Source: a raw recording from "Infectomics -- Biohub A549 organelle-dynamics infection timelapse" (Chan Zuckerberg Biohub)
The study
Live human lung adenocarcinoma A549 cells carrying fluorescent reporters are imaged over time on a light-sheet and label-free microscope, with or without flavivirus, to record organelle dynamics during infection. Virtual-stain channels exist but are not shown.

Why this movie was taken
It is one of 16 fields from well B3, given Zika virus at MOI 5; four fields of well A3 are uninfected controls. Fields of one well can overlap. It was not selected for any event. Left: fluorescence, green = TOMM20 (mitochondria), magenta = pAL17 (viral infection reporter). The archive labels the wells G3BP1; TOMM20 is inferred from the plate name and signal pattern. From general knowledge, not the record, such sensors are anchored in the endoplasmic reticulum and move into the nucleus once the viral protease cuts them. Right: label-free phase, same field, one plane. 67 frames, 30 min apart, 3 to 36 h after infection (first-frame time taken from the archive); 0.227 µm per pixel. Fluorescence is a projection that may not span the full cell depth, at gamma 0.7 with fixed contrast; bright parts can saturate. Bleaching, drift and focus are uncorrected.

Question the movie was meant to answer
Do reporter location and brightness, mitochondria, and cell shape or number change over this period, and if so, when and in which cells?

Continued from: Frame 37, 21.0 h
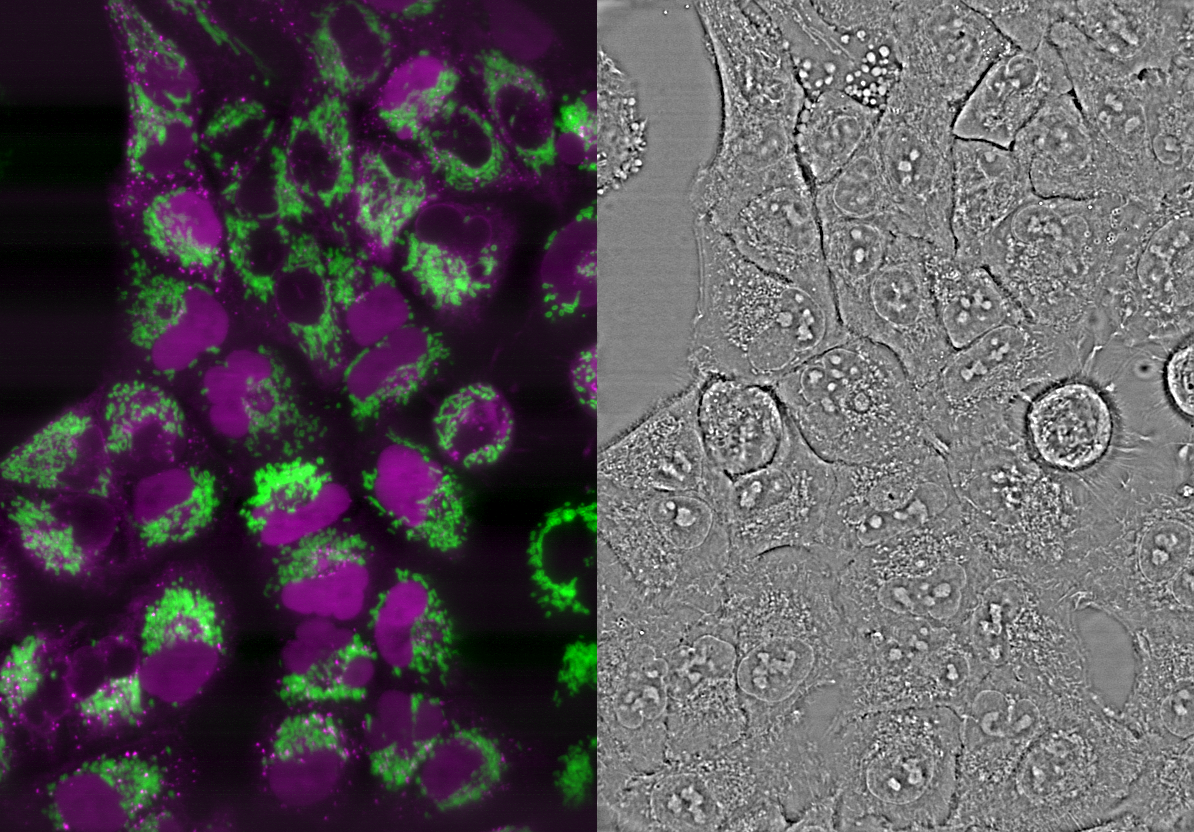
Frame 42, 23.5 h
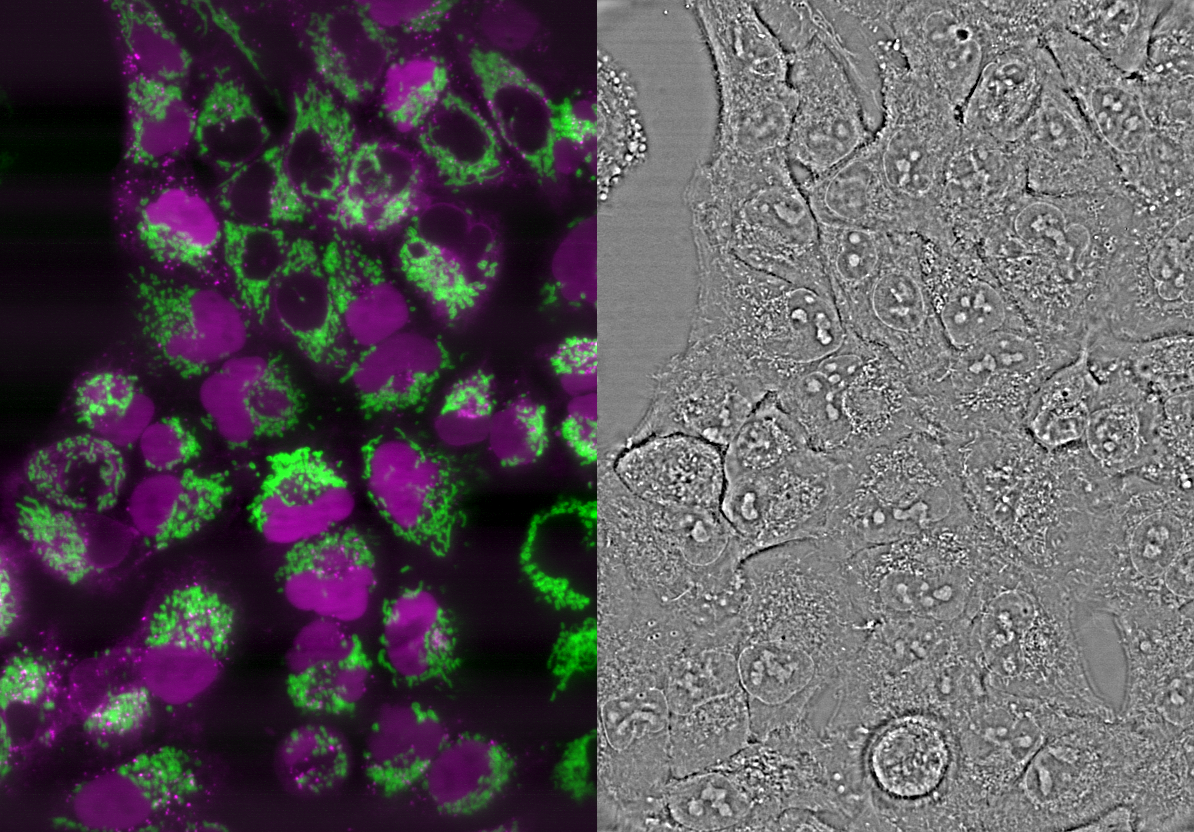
Mitosis still runs to completion in cells whose nuclear pAL17 had risen. The left gap-edge cell became a blebbing pair by 22.0 h, and the ring-mitochondria cell and its right-margin neighbour had divided by 22.5 h. Their daughters are respreading, with even nuclear pAL17 and mitochondria gathering on one side. Such quick recovery fits re-import of an existing soluble pool, so it does not show how much protease they inherited.

Two more cells follow. A lower-margin cell lost its even nuclear signal and rounded by 22.0 h; it remains round about 1.5 h later, perhaps a slower mitosis, but not yet proof of arrest. One dim left-hand neighbour rounded between 23.0 and 23.5 h, so both dim and bright cells are cycling.

The central bright group stays undivided, its nuclei indented. The capped cell's mitochondria arch around a sparser juxtanuclear zone, and a cell above shows a similar clearing, probably ER remodelling that excludes mitochondria. Threads persist, so widespread fragmentation is not evident.

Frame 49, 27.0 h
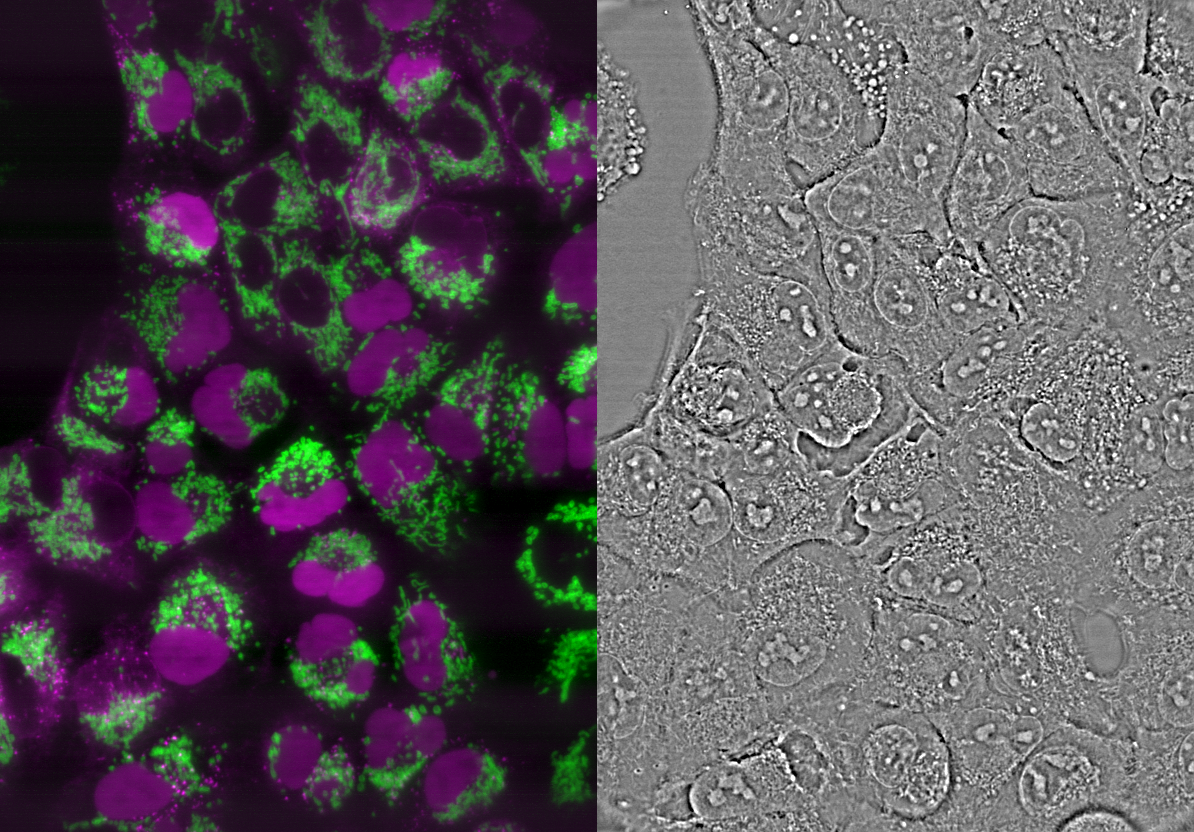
The most infected-looking cells now begin to change shape, while dim cells mostly keep their form. From 26.0 h the bright cell above and left of the capped one pulls in its margin and opens a gap, and by 27.0 h the capped cell's edge has retracted too. Weakened adhesion or raised contractility from infection is plausible, but ordinary crawling is possible. The nucleus below the cap goes from kidney-shaped to two-lobed beside a rounded juxtanuclear zone, as if growing ER compartments press on it. TOMM20 in the cap and the lower-left cell looks shorter and more dot-like, so local fragmentation is more likely than before; threads persist elsewhere.

Bright nuclei no longer behave alike. The capped cell's right-hand neighbour and the upper-left cell each lose roughly a quarter of their nuclear pAL17, while the capped cell and the cell below hold theirs, so bleaching alone does not explain it. Reduced reporter synthesis, reporter loss or a larger nucleus could.

The lower-margin cell, round since 22.0 h, had split by 25.0 h, so its mitosis took about three hours but was not arrested; its daughters regained nuclear pAL17. The dim left-hand cell divided by 24.5 h, and its daughters are still dim, so division alone does not brighten nuclei. I see no clear death.

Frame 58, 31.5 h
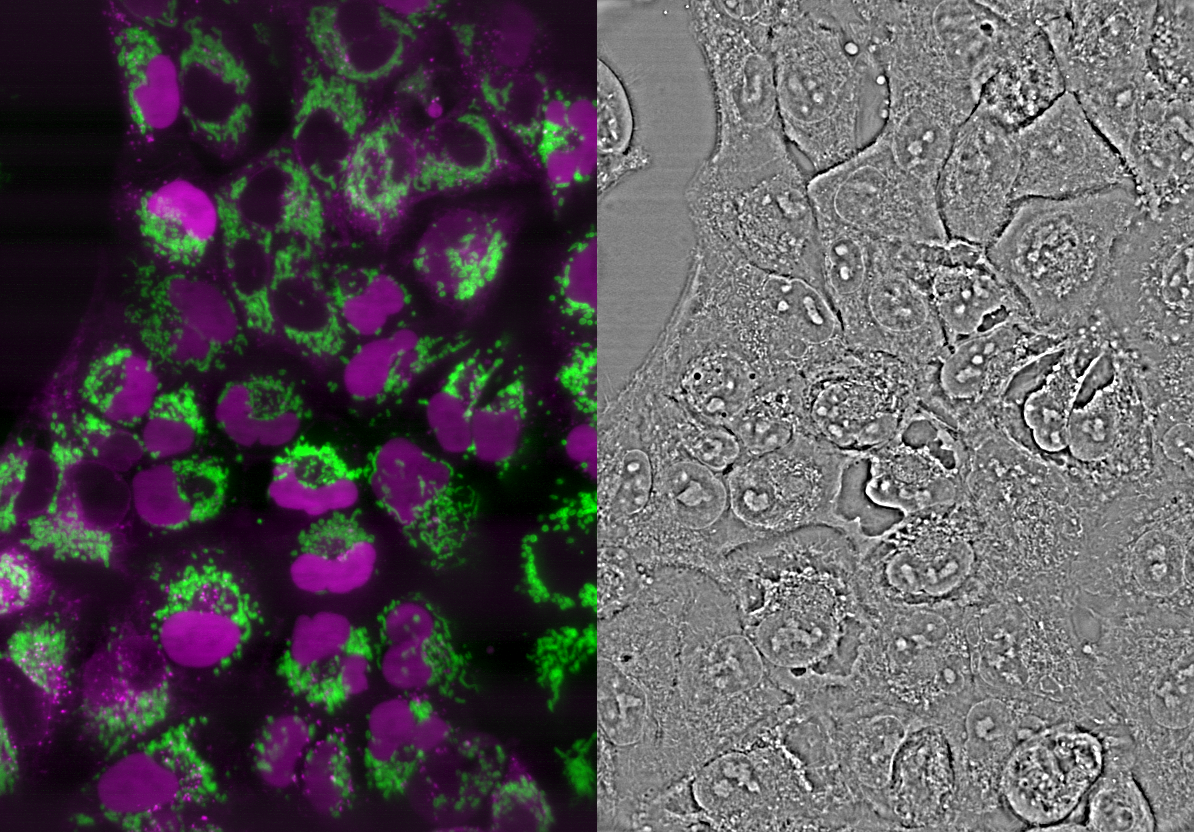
The first clear death appears, in an upper-sheet cell with raised nuclear pAL17. Its nuclear signal slips between 28.0 and 29.0 h while the cell is still intact; by 29.5 h it has burst into blebs, and by 30.0 h it is a contracted, granular body with hazy TOMM20 and only one small pAL17 bead. No daughters form. Abrupt loss of both reporters fits membrane rupture, and infection is a probable, not proven, cause.

A lower-right cell is instead entering mitosis. Its even nuclear pAL17 disappears between 29.5 and 30.0 h, as at envelope breakdown, its mitochondria scatter as dots rather than vanish, and it rounds up by 31.0 h, still undivided at 31.5 h. A cell at the lower margin has already divided, appearing as a round pair at 27.5 h.

Contraction spreads: two right-hand neighbours draw together, streaking their mitochondria, and the large lower-left cell pulls in. It can reverse, since the bright cell above the capped one has respread, so its 27.0 h retraction was not death.

The capped cell's mitochondria now ring a clear juxtanuclear zone against a crescent nucleus, supporting ER remodelling. Mitochondria also become beaded in the reporter-poor right-edge cell, but some TOMM20-rich cells in uninfected fields have similarly swollen mitochondria, so that change cannot be credited to infection. Dim cells keep threads.

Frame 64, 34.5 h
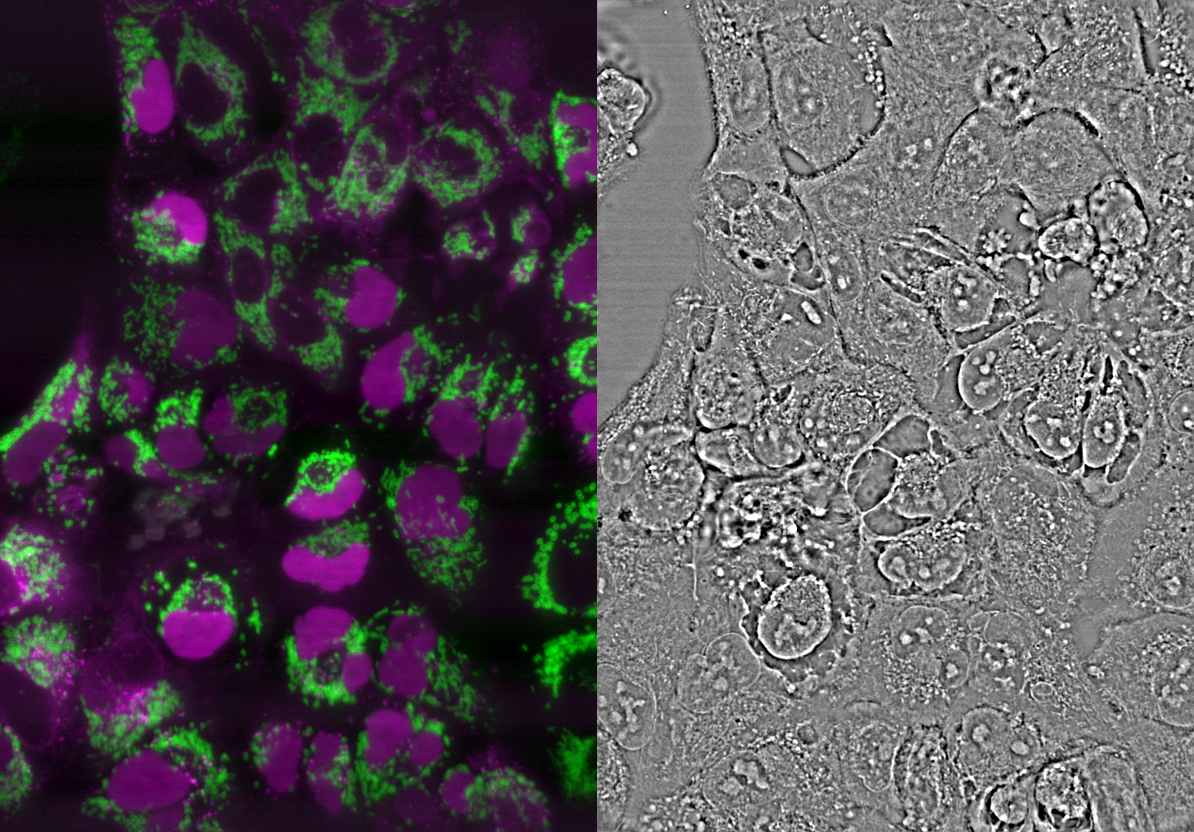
A second lysis-like death occurs in a cell with raised nuclear pAL17. The cell left of the capped one, whose mitochondria ringed a juxtanuclear zone, was intact at 31.5 h; by 32.0 h it had blebbed, with its TOMM20 hazy and its nucleus shrunken, and by 32.5 h only a faint ghost remained. Membrane failure within an hour probably released both reporters, though the trigger, viral or not, is unseen.

The large lower-left cell contracts around its nucleus but keeps bright pAL17, so it is probably still sealed. Its mitochondria break into dots, and the capped cell tightens its ring around the juxtanuclear zone. Dim upper-sheet cells stay spread with threads, but the two once-dim daughters of the left-hand cell now begin to brighten: one nucleus has roughly tripled since 30.0 h, though it is still well below the brightest. They could be reaching detectable protease activity late.

Mitosis continues. The lower-right cell cleaves by 33.0 h, about three hours after its envelope broke down, and nuclear pAL17 is returning in one daughter. An upper-right cell, round from 32.5 h, becomes two blebbing bodies by 34.5 h, each with mitochondria, amid loose blebs; division is more likely than apoptosis. A dim left-hand cell loses its nuclear outline by 33.5 h, with pAL17 puncta scattered inside, probably mitotic entry.

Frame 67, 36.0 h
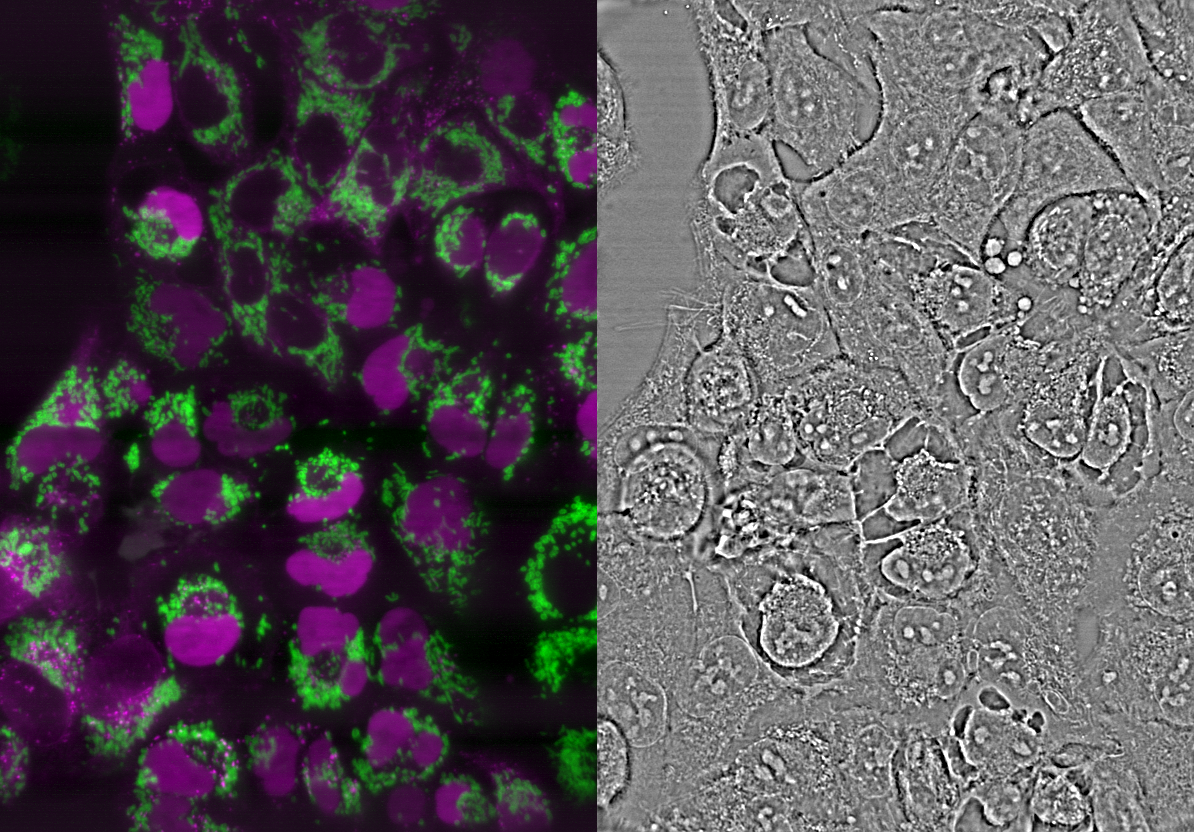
Division and movement into the dead cell's space lead this last interval. The upper-right blebbing cell completes its division: its two bodies flatten into daughters by 35.5 h, with even nuclear pAL17 and mitochondria curving around each nucleus, so its blebs were probably ordinary cleavage blebbing. The dim left-hand cell did enter mitosis, rounding by 35.0 h. It is still undivided at 36.0 h, about 2.5 h after losing its nuclear outline, too short a wait to call arrest.

Beside the lysed cell's ghost, a compact neighbour, probably one daughter of the earlier dim left-hand cell, stretches by 35.0 h into the vacated space and settles as an oval cell, probably because lost contacts let it spread. Its nuclear pAL17 keeps rising, and its probable sister at the left edge now exceeds several of the older bright nuclei, so that family was late rather than silent.

The large lower-left cell stays contracted but sealed, with dotted mitochondria and pAL17 puncta in its juxtanuclear zone. The upper-left bright cell and one near the lower margin also retract, opening gaps, while dim upper cells keep threads. Nuclear pAL17 rose from about 15 h, juxtanuclear remodelling followed, and contraction came only from about 26 h; the three tend to coincide in the same cells, probably from infection, but mitosis persists and lysis stays rare.

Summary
A549 cells kept growing as a sheet while a probable Zika response developed unevenly within it. From 3 to about 12 h, mitosis and respreading dominated: daughters filled gaps, mitochondria stayed threadlike and gathered beside nuclei, and the even nuclear pAL17 signal vanished at envelope breakdown and returned after division. From about 15 h, undivided central cells gained sustained nuclear pAL17, and more cells followed by 18.5 h. This fits NS2B-NS3 cutting the ER-anchored reporter and freeing it for nuclear import. Bright nuclei became indented beside a juxtanuclear zone, probably remodelled ER, which mitochondria ringed by about 31 h. From 26 h several bright cells retracted, some reversibly, and TOMM20 became shorter and dotted in some. Two bright cells lysed, an upper-sheet cell at 29.5 h and a central one between 31.5 and 32.5 h. Division continued to the end, and several upper-sheet cells stayed dim, spread and threadlike, so they were probably uninfected, late-infected or reporter-poor.

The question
The movie largely answers it. Bright, even nuclear pAL17 covered about 0.5% of the field at 12.5 h and 3 to 4% from 22 h; a second field of the same infected well behaved similarly, while in three uninfected fields it fell to almost nothing. The lasting rise is therefore specific to the infected well, though one well each and no viral stain leave the cause probable. Individual nuclei diverge: the capped and lower central ones roughly double by 23.5 h and stay high, the upper-left gap-edge and lower-left ones keep rising past 30 h, and the capped cell's right-hand neighbour and the upper-left cell peak at about 20 to 24 h and then lose half their signal. Dim nuclei slowly fade, as uninfected ones do. Mitochondria cluster early, a normal arrangement also seen without virus, then ring juxtanuclear zones and partly fragment in bright cells by 27 to 36 h; some swollen mitochondria also occur in uninfected fields. Cell number rises through division, with two clear losses; contraction appears from 26 h.

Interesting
1. Reporter-bright cells still divide, for example the left gap-edge cell at 20 to 22 h, so early infection may permit mitosis. Some mitoses slow: about one hour at 5 to 6 h and at 15 to 16 h, but about three hours in cells dividing at 25 and 33 h. The divisions are certain; infection of these cells is moderately likely, and the slowing could reflect light exposure. Lineage tracking with NS3 or double-stranded RNA staining, and mitosis timing in uninfected controls, would test this.

2. The juxtanuclear zone indents the nucleus and becomes ringed by mitochondria. It may be the replication compartment, which in A549 clusters on one side of the nucleus, and in related West Nile infection mitochondria condense there by 30 h (PMC13288479). The geometry is clear; its identity is probable. Correlative electron microscopy with NS4B staining could identify it. Microtubule disruption would help choose between reports that compartment formation needs microtubule transport (PMC13288479) or does not (PMC10754076).

3. One dim left-hand cell's daughters stayed dim for hours after division, then brightened from about 30 h, which argues against family-wide resistance and for late or spreading infection. Several upper-sheet cells never brightened; interferon protection or low reporter expression could explain them. Confidence in the cause is low. Viral RNA staining, a cleavage-independent reporter control and JAK inhibition would separate these.

